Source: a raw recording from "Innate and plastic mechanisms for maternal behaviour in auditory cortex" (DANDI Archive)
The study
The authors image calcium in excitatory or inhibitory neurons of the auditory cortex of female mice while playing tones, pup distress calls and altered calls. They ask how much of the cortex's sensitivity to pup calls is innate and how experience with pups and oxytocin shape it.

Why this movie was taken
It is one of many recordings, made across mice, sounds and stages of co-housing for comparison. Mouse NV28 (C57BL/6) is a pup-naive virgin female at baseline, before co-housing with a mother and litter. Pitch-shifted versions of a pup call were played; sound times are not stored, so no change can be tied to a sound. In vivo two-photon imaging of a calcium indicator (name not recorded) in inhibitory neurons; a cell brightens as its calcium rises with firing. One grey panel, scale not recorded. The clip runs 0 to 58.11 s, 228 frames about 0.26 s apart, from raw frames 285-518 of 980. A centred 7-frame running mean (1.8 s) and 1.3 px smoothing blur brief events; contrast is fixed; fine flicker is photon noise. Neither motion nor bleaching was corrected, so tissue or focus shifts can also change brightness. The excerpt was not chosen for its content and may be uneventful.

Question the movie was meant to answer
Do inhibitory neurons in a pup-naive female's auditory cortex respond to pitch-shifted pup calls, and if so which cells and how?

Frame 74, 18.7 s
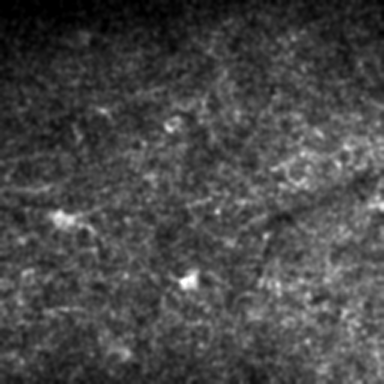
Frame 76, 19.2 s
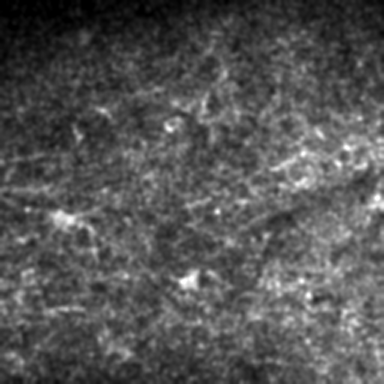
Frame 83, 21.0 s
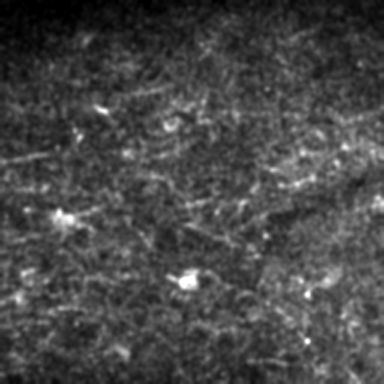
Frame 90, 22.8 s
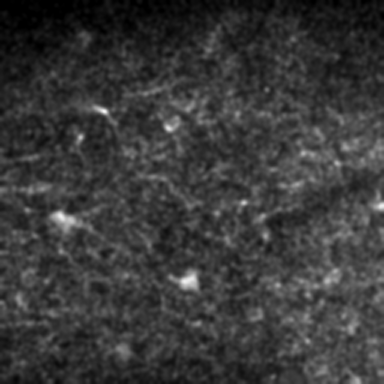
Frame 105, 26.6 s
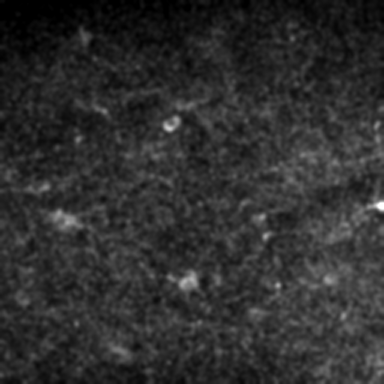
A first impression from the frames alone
The inhibitory neuropil surges about every 10 s, while most visible interneuron somata do not follow. Frames: the mesh peaks near 20.0, 30.2, 40.4 and 50.4 s. At 20.0 and 30.2 s it roughly doubles, almost nothing dims and the field hardly slides sideways. The compact and multipolar somata do not lead any of the large surges. The notes record the same schedule in other pitch-shifted-call recordings, so a sound drive is likely. Established knowledge: neuropil signal sums many axons and dendrites, including those of cells outside the plane. Inference: pitch-shifted calls already reach a distributed inhibitory population in a naive female, and analysis restricted to somata would miss much of it.

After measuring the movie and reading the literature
Inhibitory mesh flashes on a shared 10-second clock
In four of four recordings from three female mice with no pup experience, played pitch-shifted pup calls, the fine mesh of inhibitory nerve fibres in the auditory cortex brightened at the same points of a 10-second recording clock (16 of 21 clock points), which points to the unseen sounds as the driver, although no sound times were stored and many of the cell bodies brightened too.

What could not be tested comes first: there is no sound log, no silent period and no calcium-independent channel. Sound as cause and calcium as mechanism are therefore inferred.

Inhibitory neurons fill cortex with a mesh of axons and dendrites. In this naive female that mesh brightens sharply at 20.0, 30.2 and 50.4 s, to about 1.4-1.5 times the median. The 40 s event is only a slow swell, and rises near 5 and 46 s are off the beat. Alone, this movie's rhythm is marginal.

The other recordings carry the case. Counted in raw frames, average surges in all four pitch-shifted-call movies, from three mice, peak five or six frames after multiples of 40, every 10.24 s. Of 21 testable clock points, 16 exceed the off-clock level; of 21 large peaks, 16 are on the clock. Two mice that share 206 frame numbers correlate at 0.80, against at most 0.43 when shifted. Separate sessions share no clock but the experiment's. Two movies with other sounds do not show it significantly (2 of 11 clock points), but 5 of their 15 peaks fall on it, so absence is not proven. Surge sizes recur every three, or six, trials across 21 trials (p=0.0005 for three), though within single mice this is clear only in NV28. That suggests a repeating sound list.

Neither averaging nor excerpting would align unrelated windows. Uniform light or laser gain is unlikely: the brightest soma rises 4%, its surround 29%. Focus movement from a sound-triggered twitch would share the clock. Regressing out shift and image match leaves most of the surge in all four movies, but 37% is lost in NV33, where brightness tracks displacement, and 27% in 807. Movement is a plausible contributor. Hearing and sound-evoked arousal cannot be separated.

The soma claim fails as worded. In the main movie 7 of 10 compact somata rise on the clock, although 8 of 10 rise proportionally less than their surround. Over all movies 26 of 43 follow and 29 of 43 rise less, yet in NV41 only 1 of 8 does. Neuropil and somata differ in degree, by cell and by mouse.

Neuropil that outperforms somata is known in visual cortex (PMC5519560) and sound-driven interneurons are well known (PMC10345144). What is left is a recoverable stimulus clock and a call-locked response of interneuron-labelled neuropil in three naive females. The source paper was unreadable. The sound log and a soma-confined indicator would decide.

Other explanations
1. Spontaneous events or arousal cycle, under 5% as main cause: cannot share raw-frame phase across 3 mice. Likely for the 5 of 21 large peaks off the clock.
2. Laser gain or uniform stray light at trial start, about 3%: gain should scale somata and light should lift all pixels equally; the brightest main soma rises 4%, its surround 29%.
3. Axial movement from a sound-triggered twitch, about 15% as main cause, about 40% as contributor. For: image match to the mean falls at surges in 807 (r=-0.36) and 890 (-0.47); one 807 soma dims; brightness follows displacement in 890 (r=0.45); 16% of pixels dim in 890 and 30% in 998; 27% and 37% of surge size is lost on regression in 807 and 890. Against: 1% of pixels dim in 814 and 807; regression leaves most of the surge in all four; frames with large displacement off the clock are not brighter in main (0.975 against 0.971), 807 (0.92 against 1.00) or 998 (1.01 against 0.99), but are in 890 (1.11 against 0.98). Regression cannot remove pure axial shift fully.
4. Real calcium signal driven by sound-evoked movement or arousal rather than hearing, about 20%: untested; no behaviour recorded (see PMC13326863).
5. Out-of-focus somata rather than axons and dendrites: share unknown. Sharp neurites light up, and 26 of 43 compact somata also rise, so somata may contribute.

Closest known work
Nearest that I opened: PMC5519560 (passages). Two-photon neuropil in mouse V1 responds to gratings more reliably and more strongly in proportion than somata, including with GCaMP6s. Same: strong evoked neuropil. Different: visual cortex, indicator not confined to interneurons, no calls. Left as new: the same kind of response in interneuron-labelled neuropil of auditory cortex, in 3 pup-naive females, on a recoverable stimulus clock; whether it exceeds somata varied by mouse here.
PMC10345144 (passages opened): sound-evoked PV, VIP and SOM activity in mouse A1 with neuropil correction. Different: tones, noise trauma.
PMC13326863 (passages opened): spontaneous and sound-evoked movements in auditory cortex; a rival source.
PMC9905016 (abstract only): sound-evoked V1 activity stereotyped across mice and predicted by small movements.
PMC13321355 (passages opened): pup-call c-Fos in naive and experienced females; no live imaging.
PMC7677212 (source): could not be opened.

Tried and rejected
Could processing have made it? Running mean: it lengthens and lowers brief surges but cannot place them on a common raw-frame phase; the approximate inversion keeps them. Excerpting: windows start at unrelated raw frames (285, 511, 720, 535), yet phase agrees; alignment relies on the record's frame numbers. Excerpts limit the count to 21 testable clock points. Each movie's fixed contrast was inverted; saturation was 0.02% in the main movie. Projection: single plane, so axial shift remains open.
Tones and tempo movies folded at 20 and 40 frames: no lock (p 0.2-0.7); the same test gives p<0.001 at 40 frames in 807, 890 and 998.
Bright mask and first ROI pass (neurites included, trials selected): replaced by compact somata.
Assigning semitones to trials: rejected, trial origin unknown.
Field-wide travelling front: rejected, latency maps repeat only in 807.
First motion script failed, redone in checks.

